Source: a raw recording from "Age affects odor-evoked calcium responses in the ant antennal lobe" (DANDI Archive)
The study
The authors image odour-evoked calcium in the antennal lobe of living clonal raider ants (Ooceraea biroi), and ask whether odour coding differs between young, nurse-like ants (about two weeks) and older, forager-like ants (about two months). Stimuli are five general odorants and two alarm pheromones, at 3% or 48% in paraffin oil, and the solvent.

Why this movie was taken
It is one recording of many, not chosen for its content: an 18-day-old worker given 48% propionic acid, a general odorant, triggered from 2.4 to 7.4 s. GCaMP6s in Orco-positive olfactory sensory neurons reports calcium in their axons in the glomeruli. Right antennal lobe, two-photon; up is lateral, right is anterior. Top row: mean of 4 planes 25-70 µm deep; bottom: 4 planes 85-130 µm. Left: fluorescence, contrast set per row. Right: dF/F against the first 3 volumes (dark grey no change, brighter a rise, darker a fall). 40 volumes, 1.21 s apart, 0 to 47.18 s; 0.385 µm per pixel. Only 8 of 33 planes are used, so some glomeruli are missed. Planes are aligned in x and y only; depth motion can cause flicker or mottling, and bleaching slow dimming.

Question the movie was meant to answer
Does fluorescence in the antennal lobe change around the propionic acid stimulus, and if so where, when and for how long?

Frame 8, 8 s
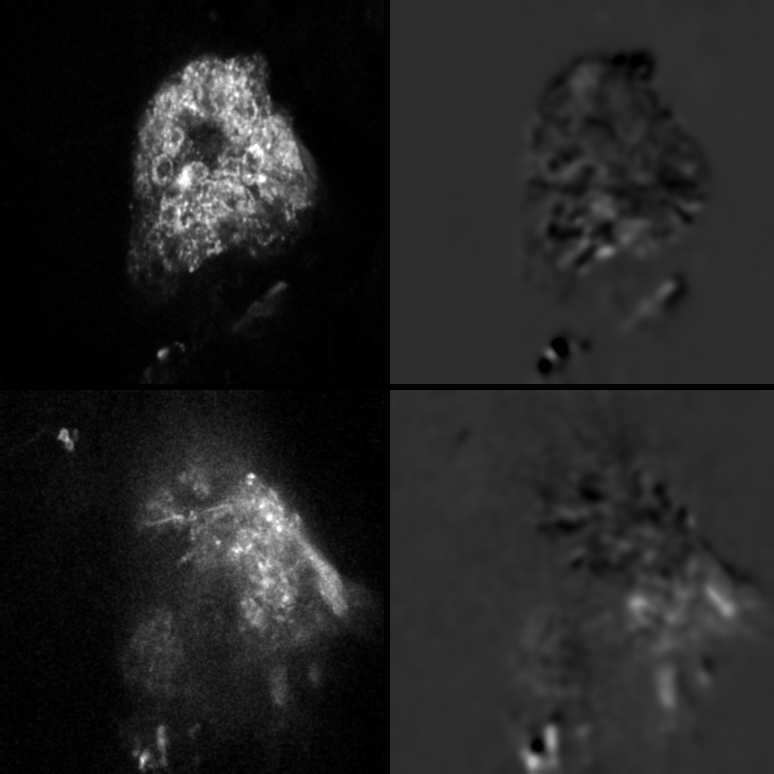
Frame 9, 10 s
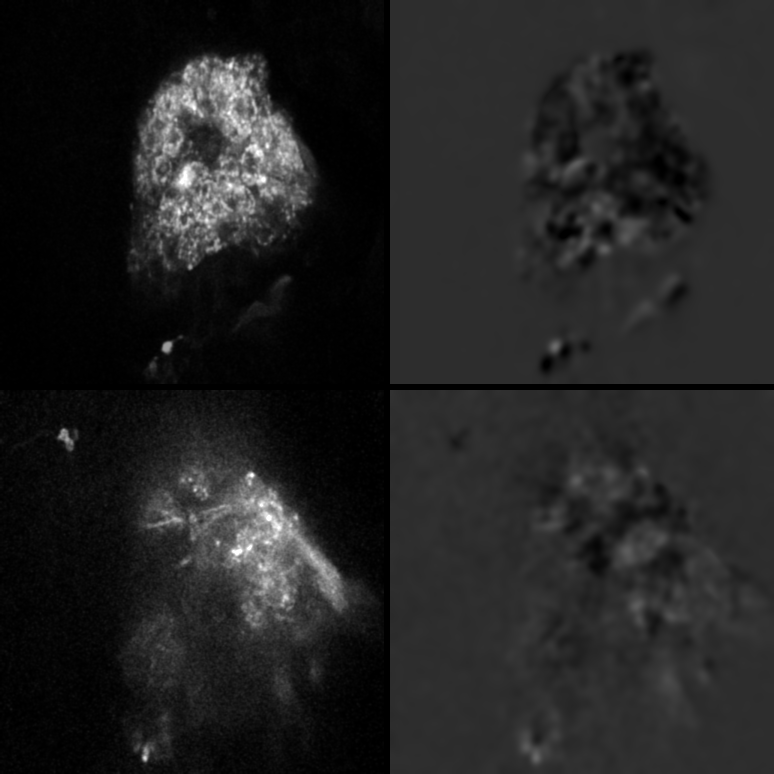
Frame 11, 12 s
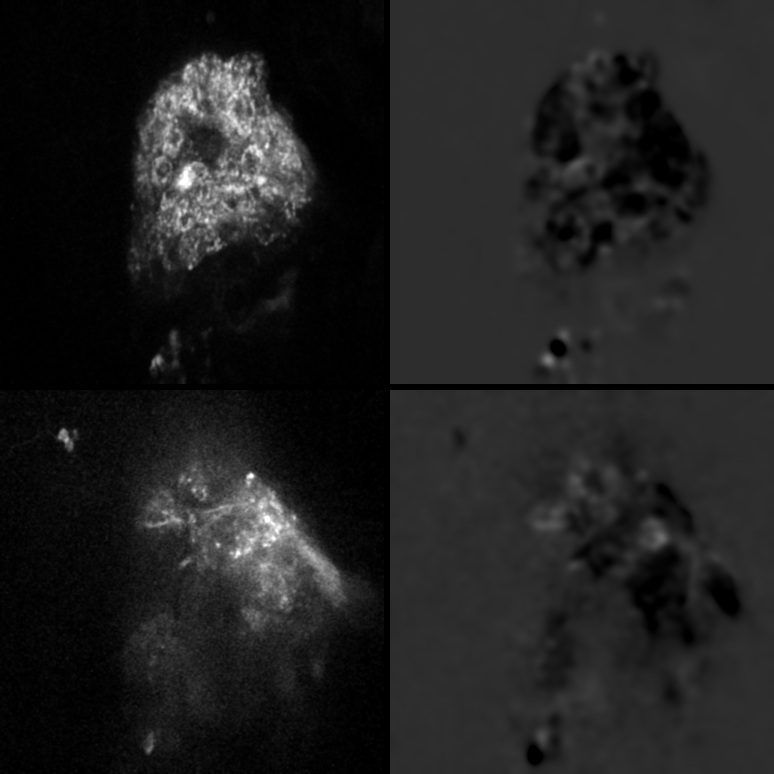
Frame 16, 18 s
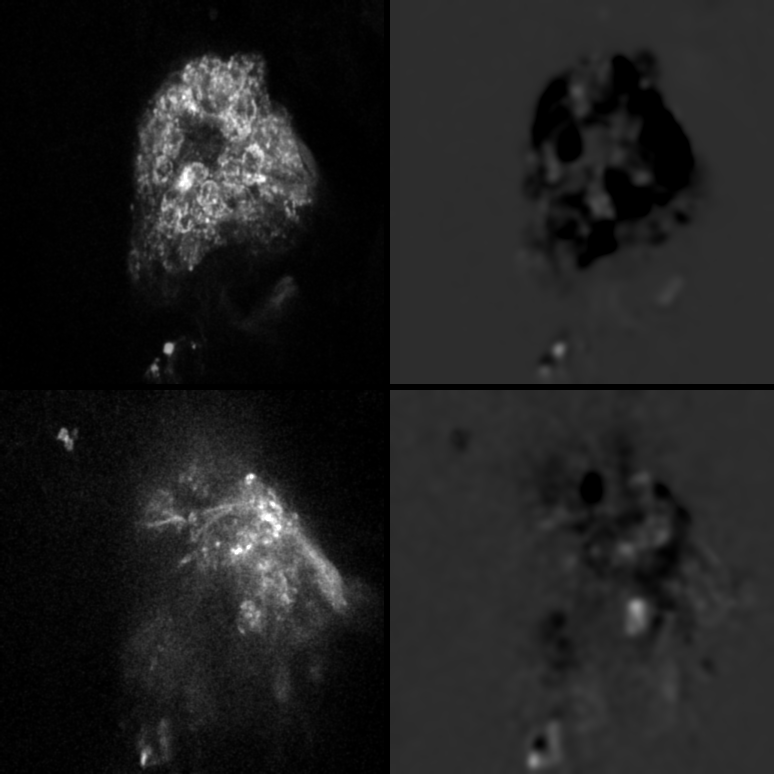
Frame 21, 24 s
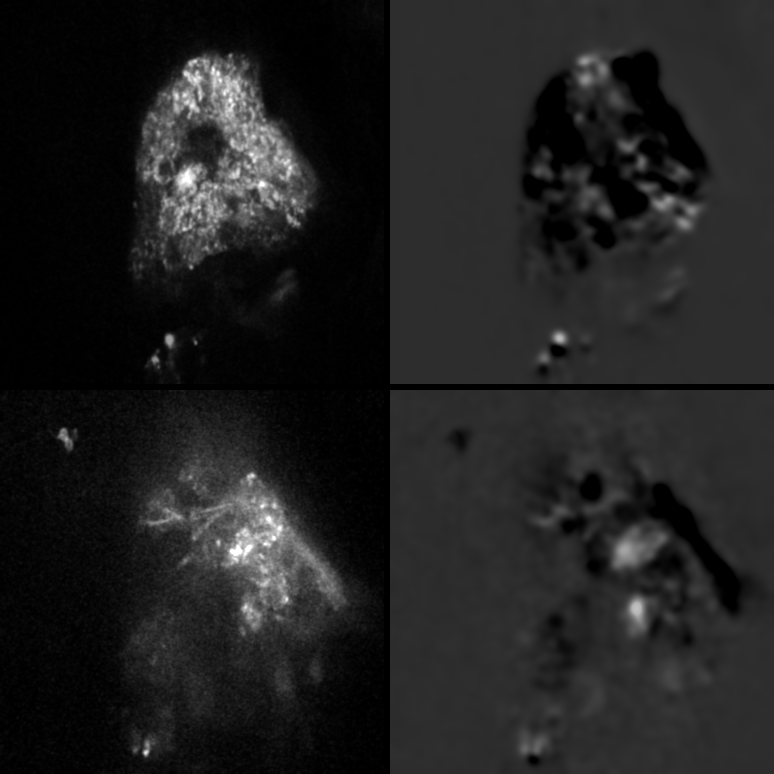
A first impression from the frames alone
Long, glomerulus-patchy loss of sensory-axon GCaMP signal after propionic acid. The main event is a fall, not a rise. From about 8 s rounded patches darken in place and keep their texture, reaching roughly two thirds of baseline by 18 s, while neighbours, including the brightest glomerulus beside the dim core, stay near rest. The earlier notes record a similar fall in other propionic acid trials and not with isopropanol. Patchiness and recovery argue against bleaching. Inhibited receptors, presynaptic inhibition or axonal acidification are inferred candidates. A lasting suppression of Orco input by a short-chain acid would change how this code is read, since analyses of peak rises would miss it.

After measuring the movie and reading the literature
Acid odour dims many ant smell-nerve terminals
In all four recordings opened, from three young clonal raider ants, a strong puff of propionic acid was followed by a slow loss of roughly 40% of calcium-sensor brightness in some groups of smell-nerve endings while others nearby held steady; the two recordings with another odour did not show this.

The axons of ant smell neurons end in glomeruli and glow with resting as well as odour-driven calcium. After 48% propionic acid the main event in the shallow lobe is a loss of that glow, as the first reader said.

What was not tested comes first. No solvent, low-dose or older-ant acid movie could be opened, planes could not be registered in depth, and there is no calcium-insensitive reference.

The loss is in raw fluorescence. The shallow mean is level to about 7 s, then slides to 0.79 near 18 s. Patches lose 35-45% while spared areas move by 5% or less; fine texture stays in place but its contrast roughly halves. Frames 24 and 27 are depth jerks.

It repeats in 4 of 4 acid movies from three young ants (lobe minimum 0.72-0.80) and in 0 of 2 isopropanol movies at the same time. In the one ant with two acid trials, patches drawn in one predict the other (-0.42 against -0.13 for spared areas; -0.30 against -0.07), and the same outlines show no such split with isopropanol. Map correlation is 0.64 against a null 95% point of 0.36. Between ants the match is weak: one shallow pair of three beats the null.

Could the processing make this? Each row averages four planes with no depth correction, so a lasting depth shift could dim some areas. A regression on motion proxies absorbed much of the change (R2 0.48-0.75) and left only 2-7% of the mask strongly down. Those proxies also absorb true dimming, and the jerk volumes contain the fall, so this neither convicts nor clears motion. Repetition of the map across trials and preserved texture speak against it. Bleaching or settling could supply much of the mean fall in two trials, but not in main or 711.

The best explanation is suppression of tonically active sensory neurons. That is inferred; receptor inhibition, presynaptic inhibition and acid effects on the sensor are not separated. The slow minimum may reflect odour lingering in the line or on the antenna.

The idea is not new. In fly ORN axons propanoic and acetic acid give negative calcium responses in some glomeruli (PMC5960692), and odour inhibition of constitutive receptor activity is established (PMC5676773). The source reports a 'very small negative deflection' to propionic acid in G2 and G3 of young ants; its maximum projection and +0.2 threshold would hide a wider fall. What is left as new is breadth, depth and slowness in these three ants: a partly reported, larger ant case of a known kind.

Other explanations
Depth motion. FOR: jerks in every movie; some residual maps resemble the fall (566, r 0.72 and 0.71; main up to 0.47), though those volumes also contain the fall; regression on x/y derivatives, deep image, Laplacian and jerk differences explains R2 0.48-0.75 of the nadir change and leaves 2-7% of the mask below -25%; jerk images alone leave 6%, 19%, 8% and 40% (main, 648, 566, 711). These proxies can also absorb true dimming, so the test is not decisive. Texture correlation did drop in some patches (566: 0.91 to 0.75, 0.89 to 0.63; 711: 0.90 to 0.66). AGAINST: same map in two separate trials; texture kept while gain halves; local dimming of baseline texture fits R2 0.94-0.95 in all four acid movies against 0.81 and 0.66 with isopropanol (local gain fitted on the same images, so partly circular). As sole cause 0.08.
Bleaching or settling. FOR: 648 and 566 slope down before the fall (-1.2, -2.6 %/s) and end low; if all end loss were fast (5 s) bleaching, their lobe nadirs shrink from 0.75 to 0.87 and 0.74 to 0.91; main and 711 stay 0.83. AGAINST: patchy, later upward slope in 4 of 4. Partial contributor in 2 of 4; sole cause 0.01.
Decay of an earlier trial's response. FOR: randomised order, isopropanol rises last tens of seconds. AGAINST: flat start and return to baseline in main and 711. 0.04.
Presynaptic inhibition. FOR: a few glomeruli rise; odour-specific chloride maps in fly OSN terminals (PMC6957311). AGAINST: few rises in these planes. Not separable, 0.25.
Acidification of axons or sensor. FOR: strong weak-acid dose, GCaMP is pH-sensitive (established knowledge). AGAINST: sparing of neighbours. Untested, 0.1.
Air-flow or solvent. AGAINST: absent in 2 of 2 isopropanol movies; authors report constant baseline to oil. Untested in pixels, 0.04.

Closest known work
Nearest: PMC5960692 (opened, in passages): Drosophila, Orco-Gal4 GCaMP1.3 in ORN axons; acetic and propanoic acid (1:200, 10 s) 'induced negative responses in some glomeruli during the stimulus', sometimes followed by positive off responses. Same chemical, compartment and sign. Different: species, lower dose, and described during the stimulus, not with a minimum well after valve closure. Left as new: breadth, depth and slowness in an ant.
PMC11265976 (opened, in passages): same dataset; same sign; 'very small', two glomeruli only.
PMC5676773 (opened, in passages): fly OSN inhibition by lowering constitutive receptor activity, confirmed with GCaMP6m in glomeruli; no propionic acid match seen.
PMC6957311 (opened, in passages): fly chloride imaging; acetic acid raises antennal chloride in Orco neurons without significant calcium response; odour-specific chloride maps in OSN terminals. Different ion and acid.
PMC2841603 (opened, in passages): Camponotus fellah, calcium decreases in 12% of responses, projection neurons, no acids, shorter.
PMC13733831 (opened, no matching text).
The earlier ant imaging study cited as reference 18 by the source was not found in the searches, so it was not checked.

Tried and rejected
Rejected as sole causes: bleaching, previous-trial decay, saturation. Depth motion: judged unlikely, not excluded.
Measurements that went against the reading: (a) motion-proxy regression leaves few pixels below -25%; (b) between-ant shallow map correlations do not beat the null 95% point in 2 of 3 pairs (0.28 vs 0.31; 0.24 vs 0.26), only 566-711 does (0.41 vs 0.36), while main against the unrelated old isopropanol ant gives 0.19 vs 0.16, and deep maps between ants are negative; (c) 711 patches applied to 566 give only -0.35 vs -0.17; (d) deep same-ant agreement is low, 0.25, though above its null of 0.08; (e) the 3-5 s map already resembles the nadir map in 648 and 566 (r 0.43, 0.30); (f) late sag in same-ant isopropanol, including an isolated deep glomerulus that also goes dark in acid trials, so not every dark patch is acid-specific; (g) no consistent relation of fall to baseline brightness (-0.12 to +0.19 shallow).
Persistence: 16 of 19 chosen patches end below -0.10, or 11 of 14 without 648, whose end average includes a jerk volume; bleaching may contribute.

